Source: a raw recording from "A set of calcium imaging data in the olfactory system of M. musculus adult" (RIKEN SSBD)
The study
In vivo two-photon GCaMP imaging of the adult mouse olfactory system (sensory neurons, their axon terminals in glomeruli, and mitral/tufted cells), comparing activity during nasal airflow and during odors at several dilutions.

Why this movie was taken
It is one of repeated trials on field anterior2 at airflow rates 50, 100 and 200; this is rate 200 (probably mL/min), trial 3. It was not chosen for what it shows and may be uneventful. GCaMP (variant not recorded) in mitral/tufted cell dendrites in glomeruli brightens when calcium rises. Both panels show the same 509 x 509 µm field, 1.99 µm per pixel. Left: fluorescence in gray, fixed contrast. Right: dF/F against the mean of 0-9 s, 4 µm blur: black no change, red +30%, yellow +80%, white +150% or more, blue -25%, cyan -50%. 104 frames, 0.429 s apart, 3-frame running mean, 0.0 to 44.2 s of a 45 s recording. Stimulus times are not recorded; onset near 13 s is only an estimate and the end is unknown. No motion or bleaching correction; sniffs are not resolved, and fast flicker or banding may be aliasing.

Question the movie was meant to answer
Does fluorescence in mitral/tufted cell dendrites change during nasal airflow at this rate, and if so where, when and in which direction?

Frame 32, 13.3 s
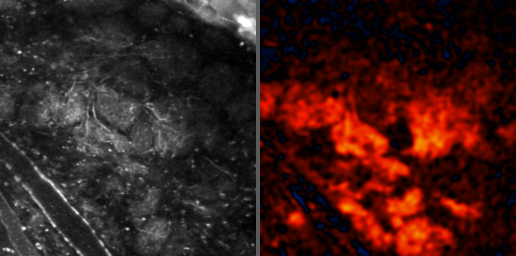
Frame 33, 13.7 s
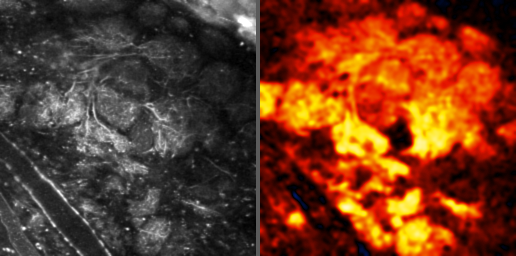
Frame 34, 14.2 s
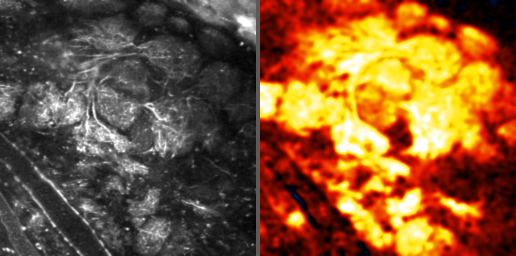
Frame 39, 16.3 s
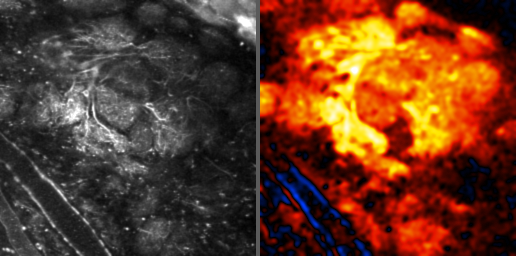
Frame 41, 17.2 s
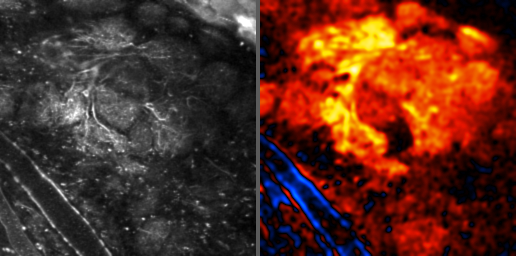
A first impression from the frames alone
A labelled glomerulus skips the shared onset, then gives its own late, brief transient. Seen: it stays within about 3% of baseline at 13.7 s while neighbours in the same scan rows are up about 80%. It then rises evenly to about 40% at 15.0-15.4 s and is back at baseline by 17.6 s, with no plateau. Recurrence in repeat trials is recorded in the notes. Same-row neighbours exclude scan timing. Inference: either slow, weak sensory drive, or early feedforward inhibition that overshoots and lifts. The absence of a plateau suggests a glomerulus tuned to change in flow rather than steady flow.

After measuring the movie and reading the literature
One glomerulus answers airflow late and only briefly
When air starts flowing through a mouse's nose nearly all imaged smell-processing units light up together, but in all six recordings checked from one field one small unit reached half of its brightness about 0.4 to 0.8 seconds later than its neighbours, glowed briefly, and did not stay lit; why is unknown.

The cause is untested: there is no axon-terminal imaging, drug, breathing trace or stimulus trace, and the one direct sign of early inhibition that could be sought, a dip before the rise, was found in 0 of 6 movies.

What is seen is solid. When air begins to flow, almost every labelled glomerulus in this field brightens together. One small glomerulus, about 30 µm across, does not. In the main movie it is at +3% at 13.7 s, when same-row neighbours are at +125%; it reaches about +60% near 15 s and is back at baseline by about 17.2 s, while the neighbours hold a plateau near +63%. In 6 of 6 movies it reaches half its rise 0.46-0.80 s after same-row neighbours. Of about 660 discs per movie elsewhere, at most one is more than 0.3 s late. It is strongly delayed rather than always silent at onset: in three of six movies it is already up 11-13% at 13.7 s.

The excerpt, projection and averaging do not produce it. Tissue shift at onset is at most 0.1 px, same-row neighbours exclude scan timing, and a simulated 3-frame mean creates no delay. It does limit timing to about one frame. Stray light supplies 4-6% of resting light against a 55-65% peak, but unlagged mixtures of neighbours still reach R2 0.49-0.77, and an out-of-plane late structure is possible.

My favoured account is weak or high-threshold, slow excitation. A monotone function of the neighbour signal with a 0.2-0.7 s lag fits with R2 0.96-0.99, and a threshold would also remove the plateau. In 200_4 the function fits almost as well with no lag (0.97). Low amplitude alone is not enough: an adjacent weak glomerulus is late by only 0.04-0.09 s.

Early suppression remains possible but is poorly supported. The fall below rest after 24 s is shared by 12 to 230 discs, and at rate 100 the neighbours fall further. Below-rest values during flow occur at 100 and 50 but not clearly at 200. 'Tuned to change' is also weak: neighbours lose their plateau at rate 50 too. The first reader's rate test cannot decide, since onset size barely changes with rate.

The nearest paper opened, PMC8059884, reports diverse glomerular onset latencies to odorants and argues that suppression mostly mirrors input. What is left as new is one lone late glomerulus to plain airflow, in one field. The source paper could not be read.

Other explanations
1. Early suppression that then lifts (about 25%). Its direct sign, a dip before the rise, was not found in 6 of 6. Subtracting 10% of neighbour light leaves -4.4% in 200_3 and -2.7% in 200_1 at 13.7 s (1-2 baseline SD) and positive values in the other four. A late fall below rest is not specific. At 24.5-27.5 s G is -4 to -12% of its 0-13 s mean, but 12, 14, 36, 37, 89 and 230 of about 660 discs elsewhere fall as low or lower, and in 100_4 neighbours fall further (-5.0 v -3.9%). During 17-24 s G is below rest at 100 (-5.8%) and 50 (-7.8%) but not clearly at 200 (-1.3 to +2.8%), a check.

2. Pure indicator or spike threshold on a shared signal with no delay (about 10%). Nearly sufficient in 200_4 (R2 0.97), poorer elsewhere (0.78-0.92). Hysteresis against it ranges from strong (0.09 v 0.54, 200_2) to weak (0.11 v 0.21, 200_4), a check.

3. Scattered or out-of-focus light (about 7%). A dark patch supplies 4-6% of G's F0 against a 55-65% peak. However, unlagged mixtures of neighbours reach R2 0.49-0.77, and a late structure just out of plane cannot be excluded.

4. Motion, row timing, display or averaging (about 3%). In simulation the 3-frame mean turned equal onsets into a lag of 0 or -0.14 s, never a delay.

'Tuned to change in flow' is not established. At rate 50 the same-row neighbours also have no plateau (+0 to +2%) after an equally large onset.

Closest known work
Nearest, opened at passages: PMC8059884. Same: glomeruli in one field respond with different onset latencies and durations in MT dendrites, and MT suppression nearly always accompanies reduced glutamate input. Differs: odorants; glutamate onset latencies 10th-90th percentile about 195-450 ms. What is left as new: one lone glomerulus lagging by 0.4-0.8 s to plain airflow, repeated in 6 of 6 movies.

PMC6597857 (opened, passages): MT latency and duration are diverse and exceed OSN diversity; clean-air inhalation excites 9.5% of sTCs and 0 of 89 MCs and can suppress some. Differs: single cells, mainly odour.

PMC8578712 (opened, passages): glutamate-receptor block delays residual tufted-cell signals by 255 ms; GABA-B block leaves latency unchanged. Supports weak drive as a source of delay.

PMC3027679 (opened, passages): rat M/T cells entrain to deodorised airflow. PMC12506969 (opened, passages): airflow discrimination. PMC3578271 (opened, passages): ON, OFF and INHIBITED juxtaglomerular cells. PMC3610170 (opened, passages): sniff-linked MT time courses. None describes such a glomerulus in the passages read.

PMC11908152: abstract opening only, not opened.

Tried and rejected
Rejected as sole cause: scan-row timing (row-detrended map and disc grid); motion; running mean (simulation); low amplitude alone (adjacent weak glomerulus); edge spill (rings); peak normalisation (absolute-rise latency).

Not rejected: threshold plus a lag. My first draft said hysteresis excluded a static threshold and that undershoot was specific to G; the later fits and disc counts do not support either.

Not decisive: rate dependence, one trial each at 50 and 100, and neighbours' onset is about equally large at all rates.

